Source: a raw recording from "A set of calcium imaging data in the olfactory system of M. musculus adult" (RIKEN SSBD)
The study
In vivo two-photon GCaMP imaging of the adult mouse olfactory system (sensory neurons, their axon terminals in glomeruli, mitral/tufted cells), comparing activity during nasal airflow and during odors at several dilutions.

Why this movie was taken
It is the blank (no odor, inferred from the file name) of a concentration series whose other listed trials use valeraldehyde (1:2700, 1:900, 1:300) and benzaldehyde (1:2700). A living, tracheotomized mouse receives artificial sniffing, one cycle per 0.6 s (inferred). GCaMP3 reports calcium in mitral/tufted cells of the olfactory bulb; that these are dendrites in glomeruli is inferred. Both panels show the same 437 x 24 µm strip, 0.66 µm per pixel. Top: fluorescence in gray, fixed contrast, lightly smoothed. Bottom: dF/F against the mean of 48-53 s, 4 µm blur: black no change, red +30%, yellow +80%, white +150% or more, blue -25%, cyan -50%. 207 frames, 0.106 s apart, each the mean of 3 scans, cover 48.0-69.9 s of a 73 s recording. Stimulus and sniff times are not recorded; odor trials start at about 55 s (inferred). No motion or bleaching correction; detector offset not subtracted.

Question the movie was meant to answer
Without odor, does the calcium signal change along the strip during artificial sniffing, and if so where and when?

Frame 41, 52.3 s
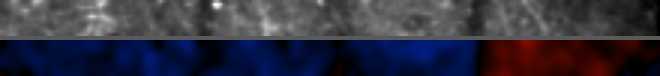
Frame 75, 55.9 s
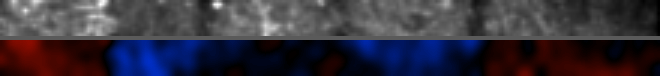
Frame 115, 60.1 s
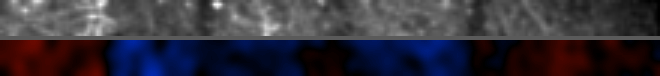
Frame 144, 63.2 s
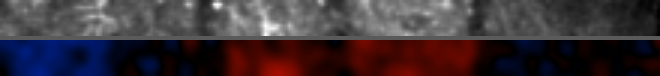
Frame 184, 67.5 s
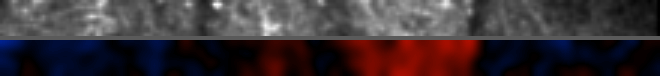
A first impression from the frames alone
Strong and weak cycles appear to alternate, giving a possible 1.2 s rhythm at twice the sniff period. In the kymograph the strongest columns fall near 56.2, 57.5, 58.6, 59.8 and 61.1 s, about 1.2 s apart, with weaker cycles between. The close-ups agree: 57.4, 58.6, 59.8 and 61.1 s are stronger than 58.0, 59.2, 60.4 and 61.7 s. The notes describe only the 0.60 s cycle. A cycle is about 5.66 frames, so sampling error should repeat nearer every three cycles than every two. Guess: slow recovery of receptor terminals or of inhibition makes the glomerulus answer fully on every second sniff. Uneven artificial sniffs or interaction with the animal's own breathing could do the same.

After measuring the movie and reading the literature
Every-other-sniff pattern, probably chance, not settled
In one brain relay in one no-odor trial, about every second artificial sniff gave a slightly stronger response for eleven sniffs; the pattern is in the data, but it keeps no steady beat and appears in none of four companion trials, so chance ordering is the likelier but unproven reading.

The tests that would settle this cannot be run: there is no repeat blank, pressure or breathing trace, varied sniff period or unaveraged scan. The claim is therefore about one glomerulus in one trial: 1 of 25 territory-trials and eleven sniffs.

Five territories follow each 0.6 s artificial sniff. The leftmost, A, rises at 55.4 s for about seven seconds. During that rise, sniffs at 56.2, 57.4, 58.6 and 61.1 s are stronger than both neighbours; 59.8 s is stronger only against the falling trend. The alternation is about +/-2% dF/F. It is a fluctuation of the whole territory, since separate halves agree. Averaging three scans and sampling every 0.106 s could not create it: a regular rhythm sampled this way gives less than a tenth of the size. The excerpt was chosen because it looked striking, and that can inflate it. Lateral image movement in that area has a component near this frequency, but it is too small and does not alternate by cycle. Axial movement is untested.

Is it a rhythm? Against: sniff strength in A is no more variable during the response than before or after. It does not alternate before stimulation, no single beat runs through the 36 sniffs (p 0.45-0.76), and the order reverses between the response and the later period. None of 20 territory-trials in four other movies shows it. Across all tests, successive sniffs resemble each other slightly more than random. For: in a period nobody had selected, after 62 s, A's peak heights alternate again (p about 0.001). Combined with the first run and corrected for 25 territory-trials, this gives 0.002-0.003. With a linear trend it is 0.34; for sniff area it is 0.11 or no support. An injected effect of the claimed size was detected in only one of four test territories, marginally in a second, so absence elsewhere is weak evidence.

I put chance ordering at about 65% and a real local alternation at about 20%. The proposed cause, slow recovery of receptor terminals or inhibition, is untested: these movies record only output-neuron calcium. Uneven sniffs are less likely, because neighbours on the same airflow do not share the pattern.

Separately, in this nominal blank A rises, B falls from 55 to 61 s and D steps up at 61.3 s, which suggests a timed valve, airflow or residual-odor stimulus (inference).

The source paper was not available. The nearest paper opened, PMC6597857, images bulb neurons under slow artificial inhalation; the passages read do not describe alternation. Searches of open papers found no such report.

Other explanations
1) Real local alternation in A, resetting at stimulus on or off (about 22%): for, the two-window peak result; against, absent before, parity flip, no support from area post, 0 of 20 elsewhere. Its cause (slow recovery of receptor terminals or inhibition) is wholly untested. 2) Tissue motion or the animal's own breathing (about 6%): x shift in the A crop has its largest peak at 0.74 Hz, unresolved from 0.83 Hz. But per-cycle x shift does not alternate (p 0.20-0.22), its sd is 0.04 px, and edge brightness changes about 0.6% per px, so lateral motion is far too small. Y shift correlates with A (r -0.7 during stimulus) but its sd is 0.008 px. Image similarity in the A crop alternates (p 0.02 in both windows); its correlation with A flips from -0.69 to +0.65, as brightness moving away from and towards the mean image would do, so it is not independent evidence of motion. Axial motion cannot be tested. 3) Uneven artificial sniffs (about 4%): C, D and E show none (p 0.53-0.89), but there is no pressure trace. 4) Sampling or display (about 2%): simulated effect over ten times too small. 5) Shot noise (about 1%): spatial halves agree.

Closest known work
Nearest opened: PMC6597857 (passages), two-photon imaging of mitral/tufted and other bulb cells with artificial inhalation. Same: inhalation-locked calcium signals and fluctuating baseline. Different: 0.25 Hz inhalations averaged and chosen to limit adaptation between inhalations; passages seen do not mention alternation. What would be left as new is only a possible local period-two at 1.67 Hz, which is not established. PMC7378796 (keyword search in the paper): respiration locking; no match for alternat-, every other, subharmonic or skip. PMC3027679 (passages): rats with nasal airflow uncoupled from breathing; its alternation is beta/gamma within a breath. Not opened, abstracts only: PMC6397952 (concentration change across inhalations), PMC4585128 (slow habituation). PMC5830510 (inhalation frequency) is not in the open collection.

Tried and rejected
Needed and impossible here: unaveraged scans, pressure or breathing trace, varied sniff period, repeat blank of A, axial motion. Run: alias simulation (rejected); pixel noise by halves (rejected); lateral motion (too small; my first statement that there was no clear peak was too strong, because the A crop peaks at 0.74 Hz); shared pump irregularity (not seen); combined-window, trend, measure, sub-region and continuous-beat tests (mixed). Positive control: an added +/-4% area alternation is detected in benzaldehyde E and main D (p 0.003), weakly in main C (0.086), not in valeraldehyde 1:2700 D (0.19). At +/-2%, the claimed size, it is detected only in benzaldehyde E (0.034), marginally in main D (0.070), missed in the other two. The 0 of 20 is therefore a weak negative outside a few territories. Main D before stimulation gives area p 0.046 and valeraldehyde 1:900 E before stimulation peak p 0.026, as expected among 75 tests. The label 'not real' states the likelier reading, not a demonstration.

